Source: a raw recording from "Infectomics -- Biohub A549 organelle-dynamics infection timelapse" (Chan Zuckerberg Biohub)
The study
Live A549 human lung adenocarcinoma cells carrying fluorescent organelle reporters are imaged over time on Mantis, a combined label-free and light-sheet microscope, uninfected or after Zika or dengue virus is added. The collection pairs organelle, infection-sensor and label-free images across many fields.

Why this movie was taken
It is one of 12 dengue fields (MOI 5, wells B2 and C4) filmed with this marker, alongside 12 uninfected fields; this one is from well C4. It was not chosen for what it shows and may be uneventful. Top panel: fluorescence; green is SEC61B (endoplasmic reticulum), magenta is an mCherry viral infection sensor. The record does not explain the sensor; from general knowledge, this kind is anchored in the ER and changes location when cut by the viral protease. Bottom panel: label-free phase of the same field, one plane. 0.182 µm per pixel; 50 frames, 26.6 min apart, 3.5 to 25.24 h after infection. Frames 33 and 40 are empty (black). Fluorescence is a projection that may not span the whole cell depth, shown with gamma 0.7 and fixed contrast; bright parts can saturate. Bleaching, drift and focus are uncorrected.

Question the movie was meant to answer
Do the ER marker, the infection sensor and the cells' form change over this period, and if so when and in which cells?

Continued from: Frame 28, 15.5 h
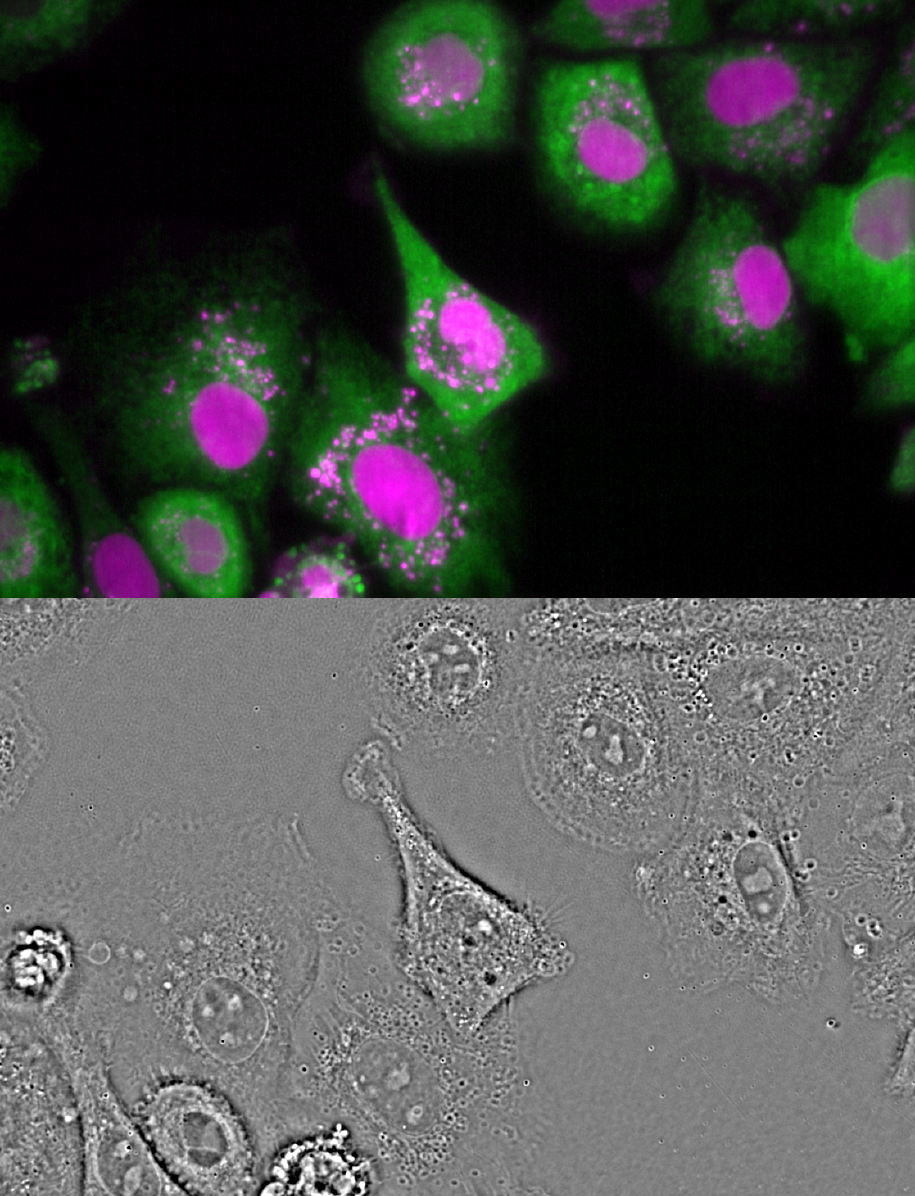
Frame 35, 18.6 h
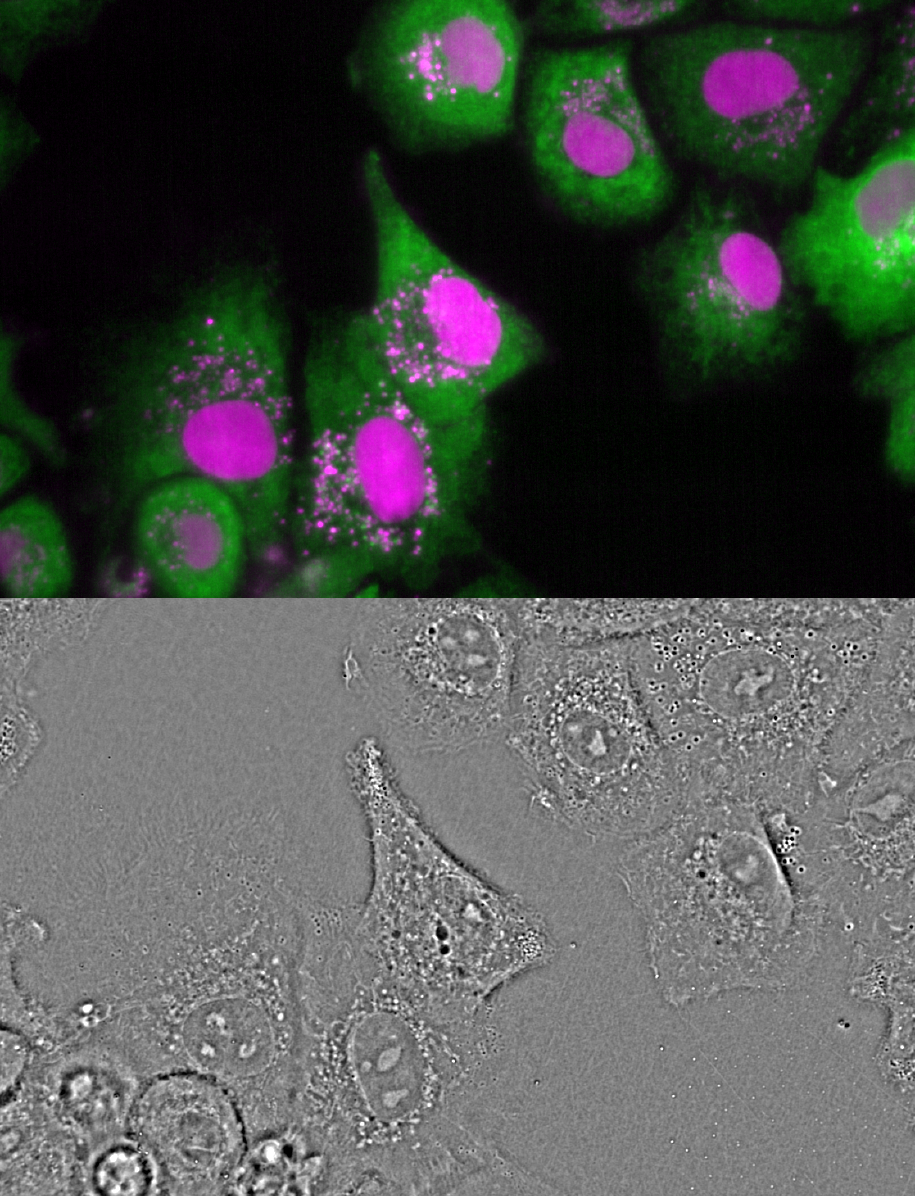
A sensor-positive cell at the left edge divides. Flat with a nuclear pool at 15.5 h, it is a smooth ball at 15.9 h with the sensor spread thinly through it, as expected when the nuclear envelope opens in mitosis. By 16.4 h two rounded daughters lie side by side; they respread with nuclear sensor again. Sensor relocation therefore does not prevent division.

The spindle-shaped cell at the lower edge, rich in nuclear sensor, vanishes between 15.9 and 16.4 h. Refractile material appears at its position and resolves into a round corpse by 18.6 h, so it probably died, the third loss in this field. The dead small neighbour loses nearly all its sensor and SEC61B signal between 15.5 and 16.4 h while its debris persists in phase; its membrane probably ruptured, though lifting out of focus could add.

Sensor build-up is levelling off: the small lower cell and strongest SEC61B expresser have held steady since about 14 to 15 h, the large spread cell since 16.4 h, and the lead cell has slipped below saturation. Only the round upper cell clearly keeps rising, as its puncta gather on one side of the nucleus.

The lead cell's perinuclear SEC61B dots become clearer, many near sensor puncta. The large spread cell narrows and its lacy outer ER gives way to a smoother, dimmer signal, from retraction, focus or remodelling. The migrating cell stalls as a wedge. Nucleoli in survivors remain distinct.

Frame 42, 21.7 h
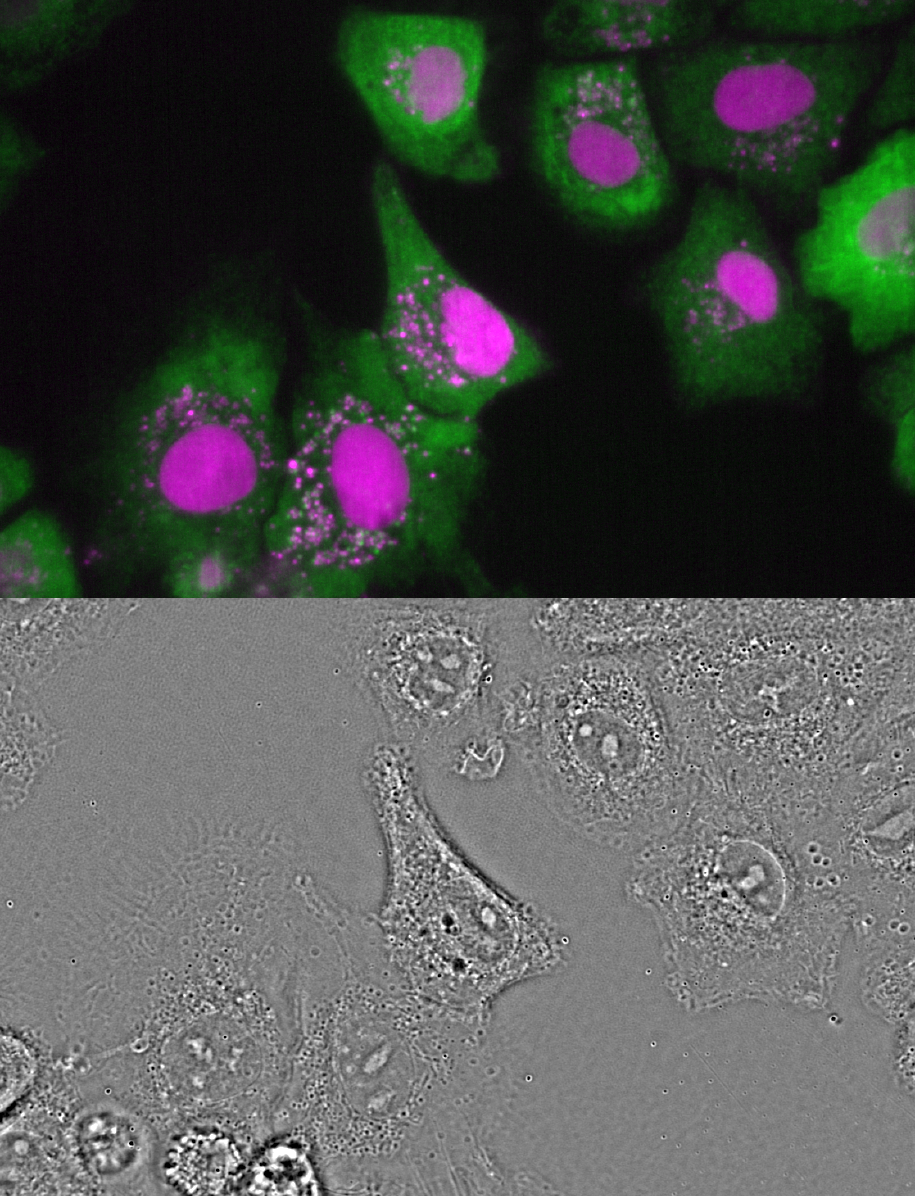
The small lower cell dies between 20.4 and 21.2 h. It was rounded but intact, with a smooth ER ring. It then breaks into refractile blebs, probably by apoptosis, and by 21.7 h little SEC61B remains around a small sensor spot, perhaps its condensed nucleus. Its nucleus looked weak only because it expressed little sensor: it was over ten times brighter than its cytoplasm, so relocation was as complete as in brighter cells. Its death therefore does not argue against a role for infection; it shows that nuclear brightness mostly reflects expression. Virus and toxicity from dying neighbours remain possible; light stress alone is less likely, since I saw no such collapse in two uninfected fields.

In most survivors the nuclear pool stays level. The migrating cell keeps a near-saturated nucleus and its wedge shape, apart from a thin extension at its tapered tip at 19.9 h that withdraws by 20.4 h. The lead cell's nucleus is now about a quarter below its peak display level, so release no longer outpaces loss, although bleaching or focus could contribute. Its puncta disperse mainly to one flank, and SEC61B dots persist among them. The round upper cell extends a ruffle by 20.4 h, withdraws it by 21.2 h, then pushes out another containing SEC61B. Survivors' nucleoli persist, and their ER shows no general collapse.

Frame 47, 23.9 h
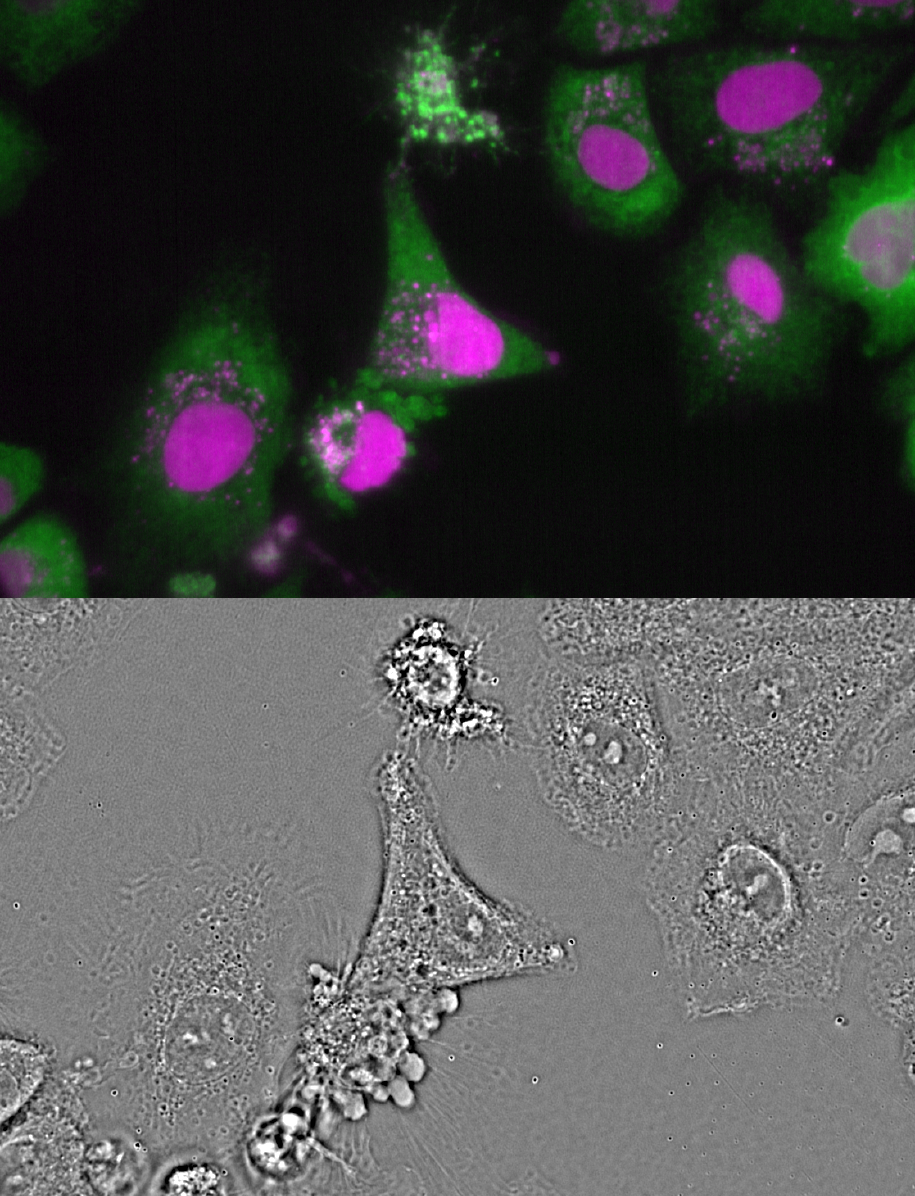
Two more cells die, bringing the losses seen in this field to six, counting the spindle-shaped cell. The round upper cell shrinks from a spread cell into a blebbing ball between 21.7 and 22.1 h. Its nuclear sensor drops sharply at that same step, leaving a small weak spot inside a still fairly continuous SEC61B shell; rounding out of the imaged depth may exaggerate the drop, because SEC61B signal halves too. Its ER then breaks up over the next hour or so, and by 23.9 h SEC61B sits in bright, separate spheres. Sensor loss here thus begins at collapse, before the ER has fragmented.

The lead cell stays spread with visible nucleoli until 23.5 h, then collapses by 23.9 h into large blebs, leaving retraction fibres. SEC61B enters the blebs, while puncta crowd around a dark vacuole-like space beside a still sensor-filled nucleus, suggesting that its nuclear envelope has not yet become leaky. Apoptosis is likely in both. The lead cell had carried perinuclear SEC61B dots for hours beforehand, so some ER change preceded its collapse.

Its long survival was only a delay, so a link between infection and death is less excluded than I argued. The near-saturated migrating cell remains intact, and dying neighbours or added light stress could contribute.

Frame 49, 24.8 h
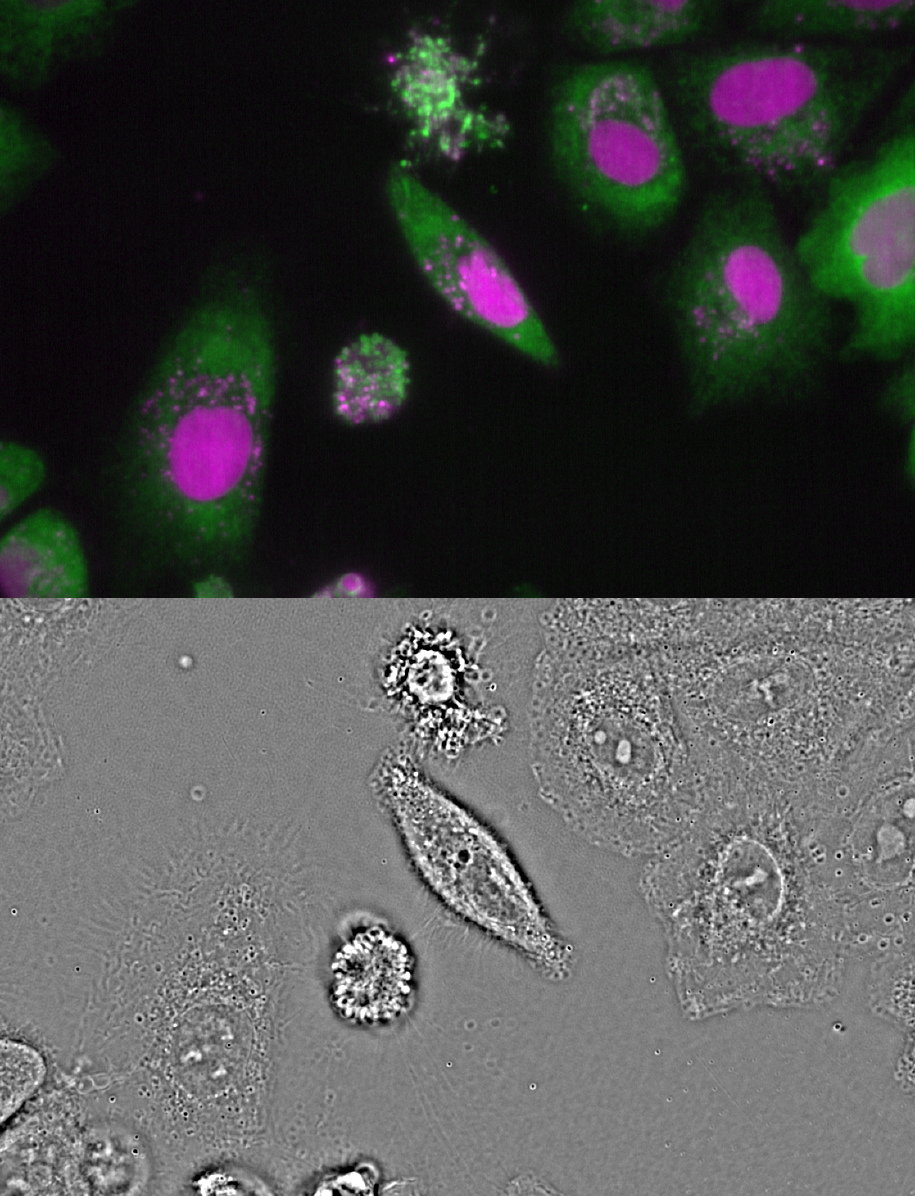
The lead cell completes its death: within one frame interval it detaches its blebbing edges, shrinks into a ball about 15 µm wide and loses its nuclear sensor. The nucleus still held a strong pool at 23.9 h, but by 24.4 h only sensor puncta and separate SEC61B spheres remain. Freed mCherry probably escaped as nuclear and plasma membranes became permeable, while puncta survived because their mCherry is enclosed or aggregated. The outcome matches the round upper cell's, but the order differs: here the nucleus kept its sensor through the collapse, whereas the round cell lost most of it as it collapsed. Both support my view that the two sensor pools differ.

The migrating cell loses its wedge shape as the broad side facing the dying cell retracts by 24.4 h, then narrows into a spindle with a slimmer nucleus. Losing contact or adhesion there is a likely cause. Its ER stays continuous and its nucleus sensor-rich, so it is not visibly dying. Elsewhere nuclear sensor persists, nucleoli remain visible and the survivors' ER shows no general collapse.

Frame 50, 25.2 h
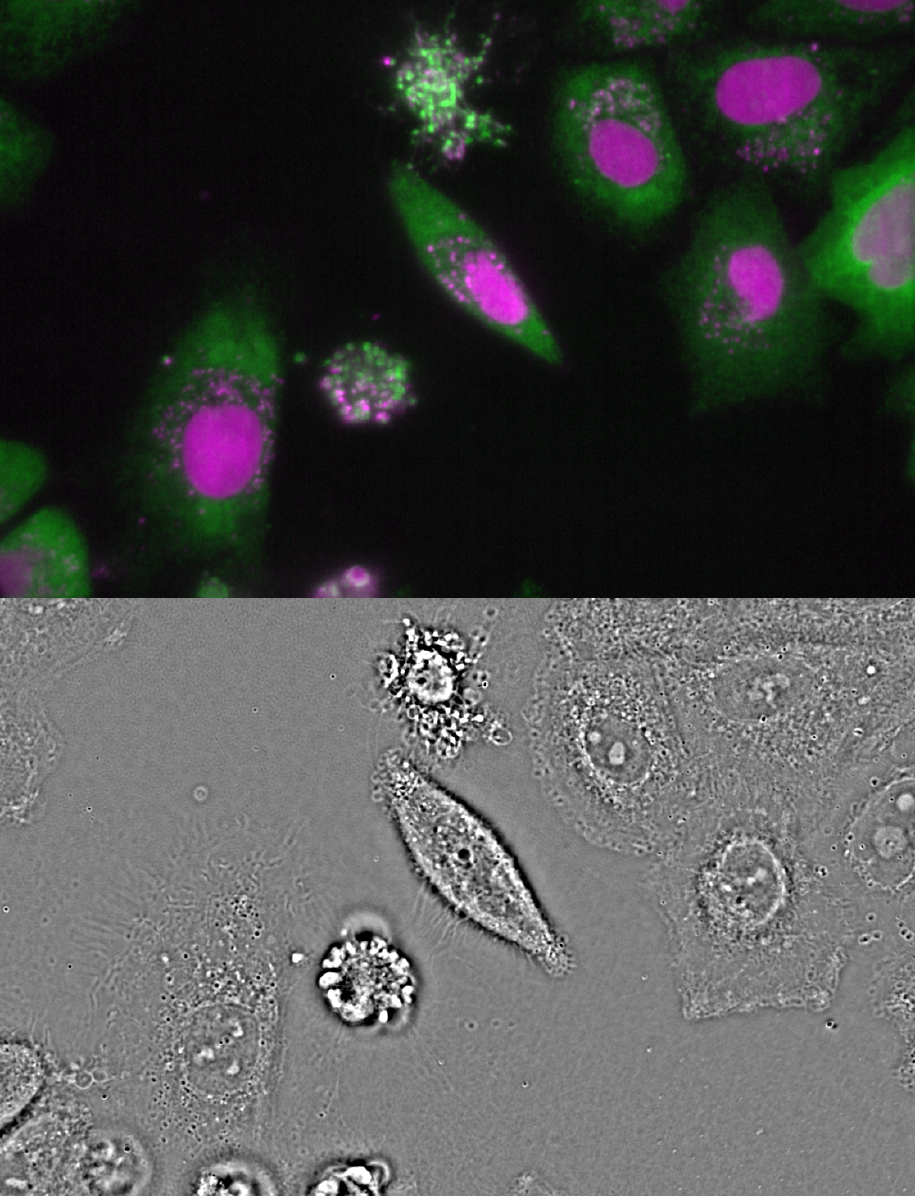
The lead cell's corpse is now loosening rather than compacting further. Its SEC61B spheres and sensor puncta stand farther apart, with puncta mostly along the lower rim and SEC61B toward the upper and outer sides. This fits vesiculated ER in a cell that can no longer rebuild its membrane network. A pale phase bleb on its edge carries neither reporter and has swollen slightly, probably a water-filled blister of plasma membrane. A small SEC61B-bearing fragment lies between the corpse and the large spread cell, possibly shed from the corpse.

The migrating cell holds its spindle shape with continuous ER and a full nuclear sensor pool, so its narrowing was not a rapid slide into death. The other survivors keep nuclear sensor, nucleoli and unbroken ER.

By the end, sensor relocation is widespread, while outright ER breakup appears only in dying cells. Uninfected fields keep dark nuclei and a steady cytoplasmic sensor over the same hours, so dengue protease is the likely cause of the relocation. The deaths are probably linked to infection too, since I saw no comparable blebbing in two of those fields, but this field cannot show what killed each cell.

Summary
Dengue translates its polyprotein at the ER and cuts it partly with NS2B-NS3 protease. The mCherry sensor is probably ER-anchored, so cleavage should free mCherry to enter nuclei, as in a published reporter (PMC9640912). At 3.5 h most nuclei were darker than their cytoplasm and the ER was continuous. Nuclear sensor built first in the lead cell and its small neighbour, clearly by 6.2 h, was widespread by 11.5 h, and levelled off in most cells between about 14 and 17 h. The diffuse cytoplasmic sensor fell as nuclei filled. Puncta persisted, probably as a separate lysosomal or aggregated pool. Survivors kept moving, with visible nucleoli and no ER breakup, and one sensor-positive cell at the left edge divided (15.5 to 16.4 h). Five cells collapsed with blebbing, probably by apoptosis: the crescent-shaped cell (13.3 to 13.7 h), the small neighbour (14.1 to 14.6 h), the small lower cell (20.4 to 21.2 h), the round upper cell (21.7 to 22.1 h) and the lead cell (23.5 to 23.9 h). The spindle-shaped cell probably also died (15.9 to 16.4 h). The ER broke into spheres during or after collapse; nuclear sensor dropped at collapse in the round upper cell, but only afterwards in the lead cell.

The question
Yes for the sensor: compare 3.5 h with 11.5 h. The lead cell and its neighbour respond first; the round upper cell and a granule-rich upper cell are late. The small lower cell and strongest SEC61B expresser look faint only because they hold little sensor; their nuclei exceed their cytoplasm five- to sixfold by 11.5 h. Two uninfected fields keep dark nuclei and steady cytoplasmic sensor throughout, so leakage or time alone does not explain the change; another dengue field of the same well relocates similarly. Overall SEC61B signal falls by roughly half here and nearly as much in uninfected fields, so most dimming is probably bleaching. ER breakup is confined to dying cells, but the lead cell gathers SEC61B into perinuclear dots from about 15 h, long before it dies, and the large spread cell's lacy outer ER becomes smoother, which focus or retraction could explain. Cell form changes through motility, division and death. I saw no blebbing collapse in the two uninfected fields, which favours a viral contribution to death but does not prove it for any one cell.

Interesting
1. Corpses lose nuclear sensor but keep puncta (round upper cell by 23.9 h, lead cell by 24.4 h). The two pools therefore probably differ, one soluble and one enclosed or aggregated; puncta also occur in uninfected cells. Confidence is fairly high. Lysosome staining and photobleaching recovery would test it, and a cleavage-resistant sensor would show which pool needs protease.

2. SEC61B dots appear around the lead cell's nucleus about eight hours before it collapses, many near sensor puncta. I saw no equal case in late frames of the uninfected fields. They could be ER delivered to lysosomes, although dengue protease is reported to cut the ER-phagy receptor FAM134B and suppress ER turnover (PMC13392929), or they could be a stress sign. Confidence is high for the dots and low for their meaning, with one clear cell. Lysosome and autophagy markers in many cells would test it.

3. Nuclear sensor brightness predicts death poorly: the small lower cell died with a dim nucleus, while the migrating cell survives near saturation. Brightness partly reflects expression, so the time since relocation, or viral RNA, may predict better. Confidence is low with six losses. Tracking many cells with a caspase reporter, viral RNA staining and a protease inhibitor would test it.

